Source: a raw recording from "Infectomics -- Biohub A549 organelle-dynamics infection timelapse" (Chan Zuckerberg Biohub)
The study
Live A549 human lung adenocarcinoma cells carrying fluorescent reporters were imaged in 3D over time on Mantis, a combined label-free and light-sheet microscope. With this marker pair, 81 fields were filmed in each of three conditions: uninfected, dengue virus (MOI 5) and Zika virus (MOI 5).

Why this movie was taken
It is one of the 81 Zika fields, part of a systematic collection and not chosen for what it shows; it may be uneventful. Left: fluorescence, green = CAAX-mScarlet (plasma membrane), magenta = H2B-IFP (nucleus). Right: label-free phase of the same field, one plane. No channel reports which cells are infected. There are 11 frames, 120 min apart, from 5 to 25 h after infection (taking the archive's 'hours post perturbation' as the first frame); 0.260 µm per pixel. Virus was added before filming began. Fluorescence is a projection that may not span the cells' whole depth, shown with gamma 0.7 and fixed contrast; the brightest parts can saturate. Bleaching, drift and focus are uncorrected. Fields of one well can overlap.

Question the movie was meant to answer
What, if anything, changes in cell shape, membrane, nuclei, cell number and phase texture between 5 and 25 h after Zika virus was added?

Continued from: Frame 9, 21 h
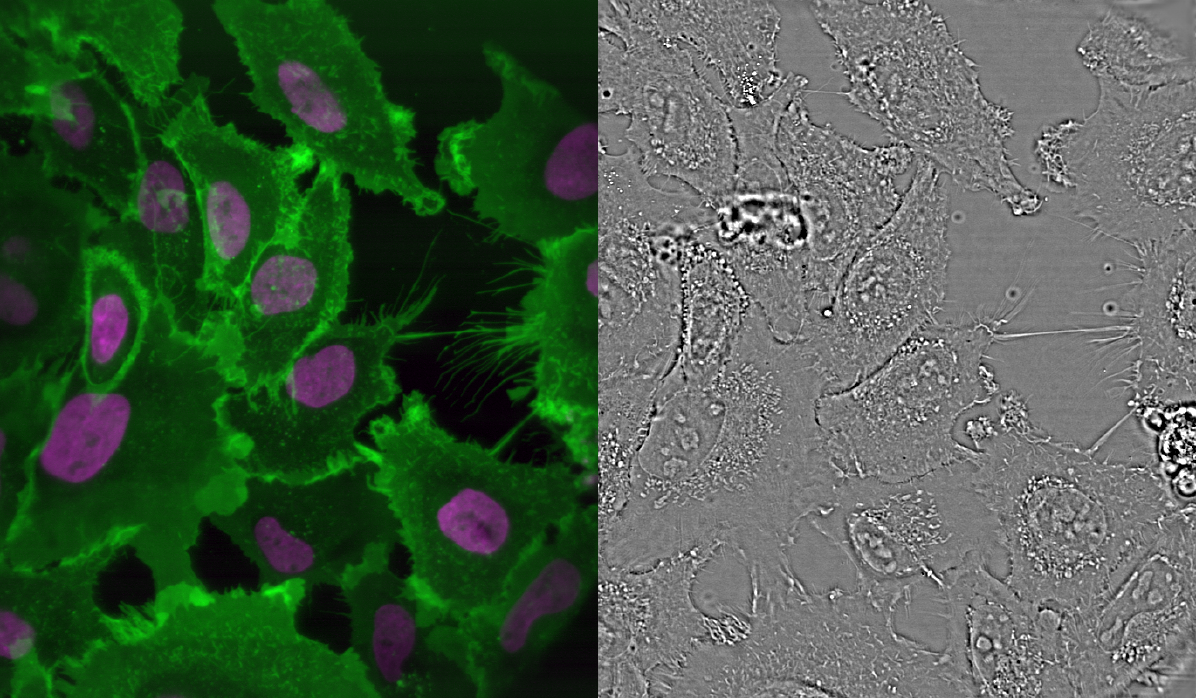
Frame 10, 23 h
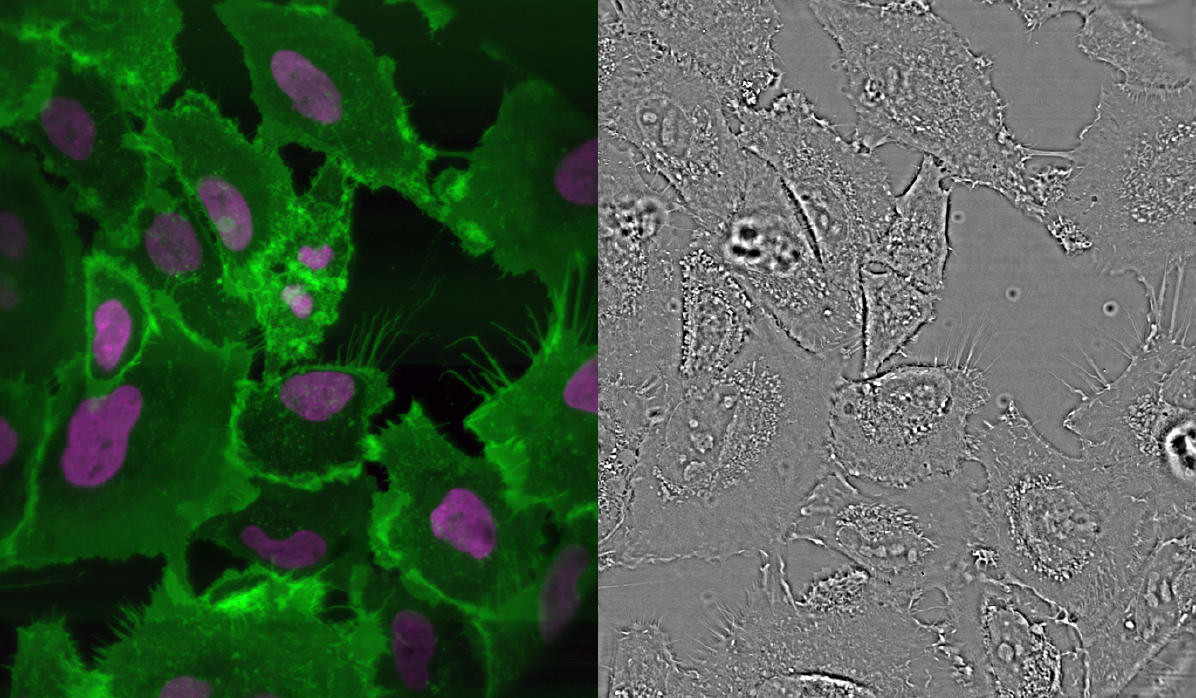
A third division has been caught. The cell in the central cluster, which had one large interphase nucleus at 21 h, now holds two small, compact, lobed H2B masses, and phase shows a boundary between two flattening cells. The masses cover about 60 µm² each against 220 µm² for the parent, but carry roughly equal shares and together about three-quarters of its H2B signal. These are probably daughters in late telophase or early G1, with chromatin still decondensing and surplus membrane folded into CAAX-rich ruffles. Apoptotic fragmentation could also split chromatin, but the even split and the flat, non-refractile pair argue against it. This cell could still complete mitosis late in the film, whether or not it was infected.

The cell below has drawn in its right-hand tip, leaving retraction fibres. The right-hand cells have partly reversed their withdrawal: one spreads a new lamella leftward and another meets the upper cell again, so that separation was ordinary motility.

The two refractile bodies have shrunk or shifted, as loose remains would, and a granular patch that already lay left of the upper-left remains has moved toward the left edge. One lower daughter's nucleus is more bent and the large left cell's nucleus is newly notched, both probably mechanical. None of this is Zika-specific.

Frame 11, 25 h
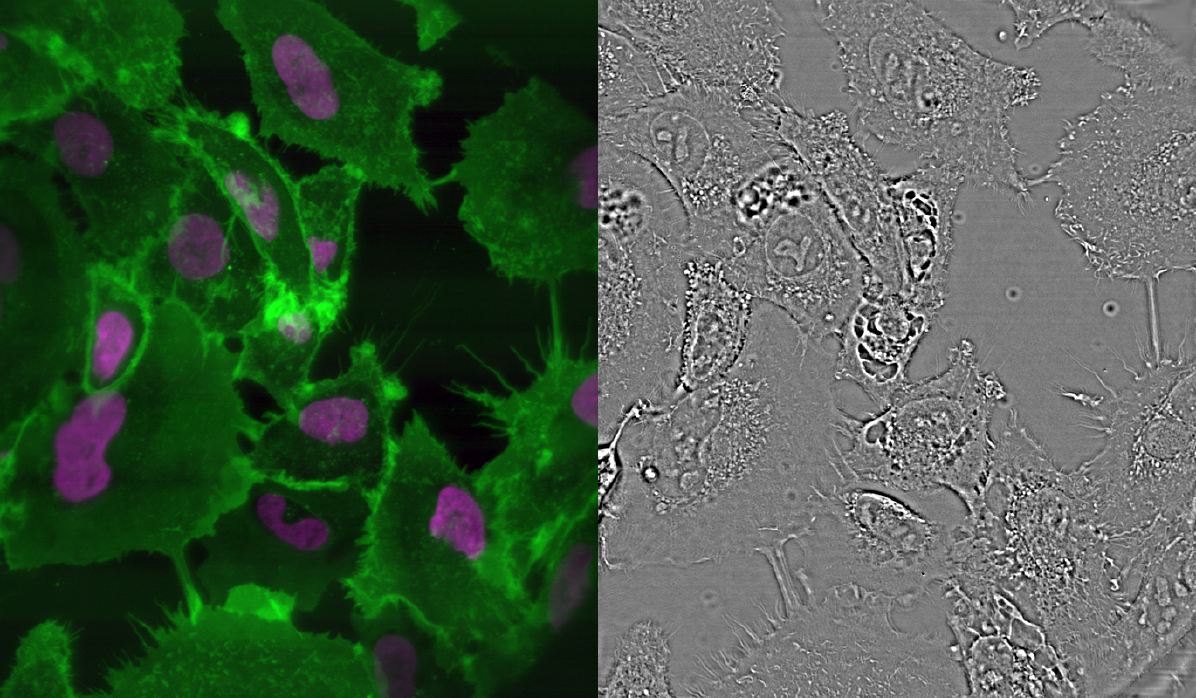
Several cells have filled with vacuoles, the clearest change of cytoplasmic texture in the film. Phase shows dark, bright-rimmed compartments packed around the nuclei of both presumed daughters in the central cluster; the cell below them has smaller pockets, and the lower-right cell, probably a daughter of the 17–19 h division, has coarse ones. The central daughters' H2B masses stay small, at 60 to 70 µm², and a dense CAAX fold lies against the lower one; by contrast, the 13 h pair had flattened with nuclei near 150 µm² one frame later. Division alone is a poor explanation, because similar perinuclear vacuoles arise in other fields of this Zika well, including cells that kept one interphase nucleus, whereas three uninfected fields of the same age show only small droplets. In other work Zika causes ER-derived vacuolation and paraptosis-like death (reviewed in PMC6971992), so a viral effect is now plausible, but compartment identity and these cells' infection are not shown.

Elsewhere, cells are contracting and breaking contacts, leaving CAAX-lined tethers below the large left cell and between the right-hand cells. The bent lower nucleus has curled further around a small group of CAAX puncta, and the large left cell's nucleus is deeply indented where perinuclear granules crowd it; organelles or the cytoskeleton probably press on both. The right-edge refractile body is gone, probably drifted away, and a strongly refractile cell edge has appeared at the left.

By 25 h most cells remain attached with intact nuclei, so vacuolation affects a minority rather than the whole field.

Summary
A549 cells spread by pushing out lamellae, pull with actomyosin, and divide by rounding and respreading. CAAX-mScarlet outlines this membrane work and H2B-IFP follows the chromatin. From 5 to 11 h the cells crawled over open substrate, drawing out and releasing retraction fibres. By 15 h they had filled many gaps. From 21 h several contacts reopened, some only briefly.

Three divisions were caught or inferred: upper left (late mitosis at 13 h, two spread daughters at 15 h), lower centre (between 17 and 19 h) and central cluster (by 23 h). One upper-left cell, carrying vacuole-like bodies since 5 h, collapsed at 17 h and probably died, leaving refractile remains. At 21 h a blebbed cell with fragmented H2B, probably apoptotic, lay at the right edge. By 25 h the two latest daughters and some nearby cells had filled with perinuclear vacuoles. Zika's known cycle, RNA replication in remodelled ER, was not directly visible here.

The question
Partly answered. Shape and contacts changed continually, but through reversible spreading and retraction (11, 15 and 21 h). CAAX labelling rearranged in ruffles, tethers and folds without a lasting redistribution. Nuclei remained mostly interphase and intact; some were lobed at 5 h and others at 25 h, and lobed nuclei are about as common in uninfected fields. H2B dims in uninfected fields too, consistent with bleaching. Divisions added cells and one or two probably died; migration across the field edges makes net cell number unreliable. Phase texture changed most: perinuclear granules looked crisper from about 19 h, and vacuoles appeared in a minority of cells by 25 h. That change looks associated with infection: at 25 h three Zika fields each held about 40 compact dark pockets near nuclei, against 10 to 12 in three uninfected fields. With one well per condition, no infection marker and denser uninfected cells, this is an association, not proof for any one cell.

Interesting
1. At 25 h, vacuoles surround the nuclei of both 23 h daughters and fill a lower cell, probably a daughter from the 17–19 h division; a cell below the cluster has smaller pockets. Division is not required: in another field of this well two cells vacuolated between 17 and 19 h while keeping a single nucleus. In other work Zika causes ER-derived vacuolation and paraptosis-like death (PMC6971992), and in A549 cells at MOI 1 titre rises sharply from 16 h, with about 30% infected at 24 h (PMC8265652), which fits late vacuoles in a minority. Macropinocytosis or other stress is not excluded. An ER marker, dextran uptake and viral-antigen staining, in replicate wells, would separate these.

2. One presumed 19 h daughter has a nucleus curled around CAAX puncta at 25 h, and the large left cell's nucleus is deeply indented beside crowded granules. In other work Zika replication compartments gather beside nuclei, but bent nuclei occurred here from 5 h, one straightened by 17 h, and uninfected nuclei are lobed too. A viral link is speculative. Staining NS3 or double-stranded RNA, Golgi and microtubules would test it.

3. A CAAX spot stayed with one nucleus from 5 h until division between 17 and 19 h, then vanished. It could be a nuclear-envelope infolding or an adjacent vesicle; association is likely, location unknown. Optical sections with a lamin marker would decide.

